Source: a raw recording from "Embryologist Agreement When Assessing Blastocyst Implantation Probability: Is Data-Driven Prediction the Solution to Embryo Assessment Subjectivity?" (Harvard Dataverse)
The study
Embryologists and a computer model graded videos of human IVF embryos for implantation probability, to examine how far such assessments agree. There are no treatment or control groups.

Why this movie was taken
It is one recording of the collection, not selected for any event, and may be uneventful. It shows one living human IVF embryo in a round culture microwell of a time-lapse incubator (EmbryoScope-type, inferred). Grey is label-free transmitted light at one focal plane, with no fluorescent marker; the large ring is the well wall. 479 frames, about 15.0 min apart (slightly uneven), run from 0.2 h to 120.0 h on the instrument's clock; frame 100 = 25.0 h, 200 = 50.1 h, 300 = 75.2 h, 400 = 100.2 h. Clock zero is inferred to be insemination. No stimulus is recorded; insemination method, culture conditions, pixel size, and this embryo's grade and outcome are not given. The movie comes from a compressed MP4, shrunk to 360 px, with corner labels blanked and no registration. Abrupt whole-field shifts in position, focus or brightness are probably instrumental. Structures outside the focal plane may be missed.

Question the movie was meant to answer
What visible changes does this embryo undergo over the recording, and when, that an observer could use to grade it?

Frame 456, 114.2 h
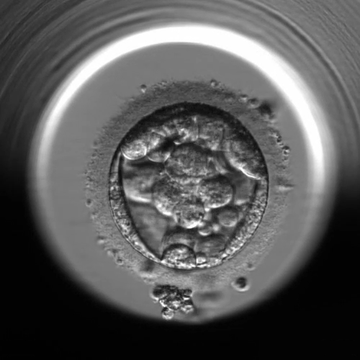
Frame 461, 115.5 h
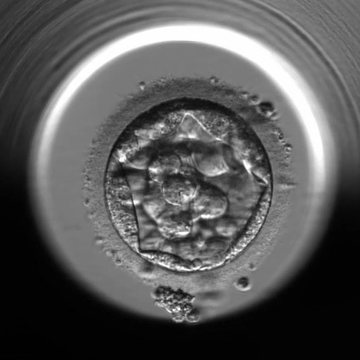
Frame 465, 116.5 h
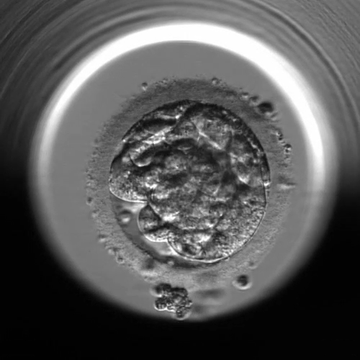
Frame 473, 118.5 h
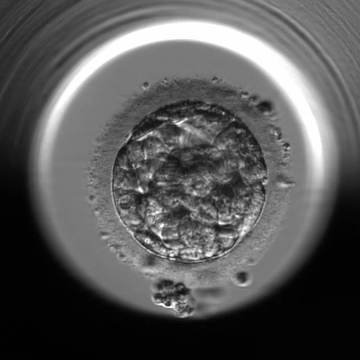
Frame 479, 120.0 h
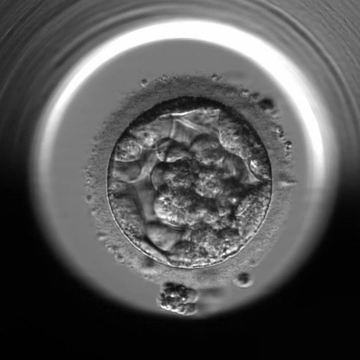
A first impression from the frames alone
Blastocoel empties within one frame interval after local wall thickening, then the embryo refills the zona in about two hours. Seen: the blastocyst is open and angular at 115.5 h and a dense folded mass at 116.5 h; denser viewing placed the loss between 116.2 and 116.5 h. One lateral wall region thickened from about 115.0 h and a central cell probably divided at about 115.5 h. By 118.5 h the embryo fills the zona again. Established: collapse and re-expansion are known in human blastocysts. Inference: the sequence of local thickening, fast leak and resealing fits a junction opened by mitotic rounding or contraction. The thickened region still touched the zona at 116.5 h while its neighbour retracted, so the leak may lie at the boundary between them.

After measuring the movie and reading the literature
Embryo deflates beside an apparently dividing wall cell
In one human embryo, a stretched cell of the outer wall rounds up and apparently splits in two, and within about half an hour the fluid-filled cavity suddenly empties, with the wall folding inward at the split; whether the split caused the emptying is untested.

What is untested comes first: one collapse was available, so nothing here shows that cell division caused it. Matched windows across many embryos, chromatin, a junction marker, a fluid tracer and other focal planes would be needed, and none is available.

The collapse is real. From 116.25 to 116.5 h the blastocyst turns from a full cavity into a folded mass. The frame difference is the largest of the late movie, while background position and brightness hold steady at that step. Fitted radius goes from 89 to 82.5 px in one interval, then drifts to 78.5 px. The surface touches the zona again after about two hours, but the zona has recoiled; at 120 h the radius is still 85 px.

The thickening is more specific than first described. One wall profile, spanning about 98 degrees, shortens to 60 degrees while doubling in thickness (hand readings), its neighbours spreading along the zona as it withdraws. At 116.0 h it carries a furrow and becomes two lobes; at 116.25 h a notch reaches almost to the zona. One frame later the wall is folded inward with its tip at the same angle, about 160 degrees. The upper lobe stays on the zona and the lower one is off it. The boundary the first reader suspected thus lies inside the thickened region.

I infer a mural trophectoderm division: about 45 min from rounding to furrow fits the published 51 min. A small inclusion remains visible in the wall until 115.75 h, and no chromosomes can be seen, so contraction without mitosis remains possible.

The counts restrain the claim. Of two resolved wall-cell splits, one was followed by collapse; the split in LIDI_1272 was not. OITB_401 may contract slightly with no split resolved. Division is therefore not sufficient, and whether it is necessary is unknown. The notch could merely be the fold line for fluid lost elsewhere.

Compression, shrinking and the 15-min interval cannot produce a sustained loss of size over 15 frames. The single plane could hide the true leak or add cells from other depths to the two-lobe appearance, and the interval hides the order of events within the collapse.

The nearest paper opened links human blastocyst contraction to few trophectoderm cells per area and asks for imaging just before it (PMC6334947). What is added is one such sequence. The source record does not treat it and its paper was not available. Mouse work recalled but not retrieved suggests the mechanism is known, so I rate this a likely human case of a known kind.

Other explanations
1) Furrow as fold hinge only, leak elsewhere or out of plane. For: one focal plane; shells fold at weak lines. Against: only the closeness in time and the depth of the notch. 0.3.
2) Chance coincidence of an ordinary division and an ordinary collapse (overlaps rival 1). For: human trophectoderm interphase is about 18 h, so with tens of cells one divides often; LIDI divided without collapse. Against: place as well as time agree, but once. 0.25.
3) Pressure failure of few, very stretched cells with no role for division. For: PMC6334947 found more frequent contraction with fewer trophectoderm cells per area; the wall profile here spanned about 98 degrees. May instead be a predisposition. 0.25, overlapping rivals 1 and 2.
4) Local contraction of the wall without mitosis. For: no chromatin; inclusion persists. Against: two-lobe split with mitosis-like timing. 0.2.
5) Tilt, refocus or drift. Against: background and brightness steady at the step, sharp edges, neighbours spread as the profile shortens. Under 0.05 for the collapse; perhaps 0.1 that cells from another plane contribute to the two-lobe look.

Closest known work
Nearest opened: PMC6334947 (passages). Same: contraction of human blastocysts, attributed to junctions prone to collapse by an unknown mechanism; fewer trophectoderm cells per area go with more contractions; asks for live imaging just before contraction. Differs: thawed embryos, no single-cell event before contraction in the passages read. Left as new: one described sequence of wall-cell rounding, split and collapse at the same place.
PMC7618924 (passages): mitosis timing and cycles of growth and collapse in human blastocysts; no link between a division and a collapse in the passages read.
PMC10546075 (passages): meta-analysis of spontaneous collapse; mechanism unclear, pump or junction failure proposed.
PMC10158982 (passages): tight-junction seals prevent collapse; no mitosis trigger in the passages read.
PMC6912163 (opened, no match for collapse or mitosis).
Memory only, not retrieved: mouse work (Chan et al., Nature 2019) linking trophectoderm mitosis, junction leakage and lumen collapse. It is a lead, and if right the mechanism is already known in mouse.

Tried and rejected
Jump of stage, focus or brightness: rejected. Earlier collapse in the main movie: the sampled frames of 410-450 show gradual cavitation only. Older lower-left fragment and cleft as a standing weak point: at about 109 degrees by rough reading of a check, not 160.
OITB frame 413 as a second case: frame difference 39.3 but the whole embryo moves; fit unstable (117.5 px at 413; 111 before, 108-109.5 after); cells shorten without a clear split; not counted. If it is a real contraction, it is one without a resolved division and counts against the claim.
LIDI: the fit jumps from 95 to 104 px between frames 402 and 404, before the split, probably switching between edges; only 404-412 (104-106 px) was used, on alternate frames. OITB fits in a check started from a wrong centre and were discarded. The radius of a check follows the zona after collapse and served for trend only. Wall thickness, angles and area loss are single, unblinded hand readings. Small body in the gap at frame 465 not interpreted. Chan et al. not found in 10 searches.

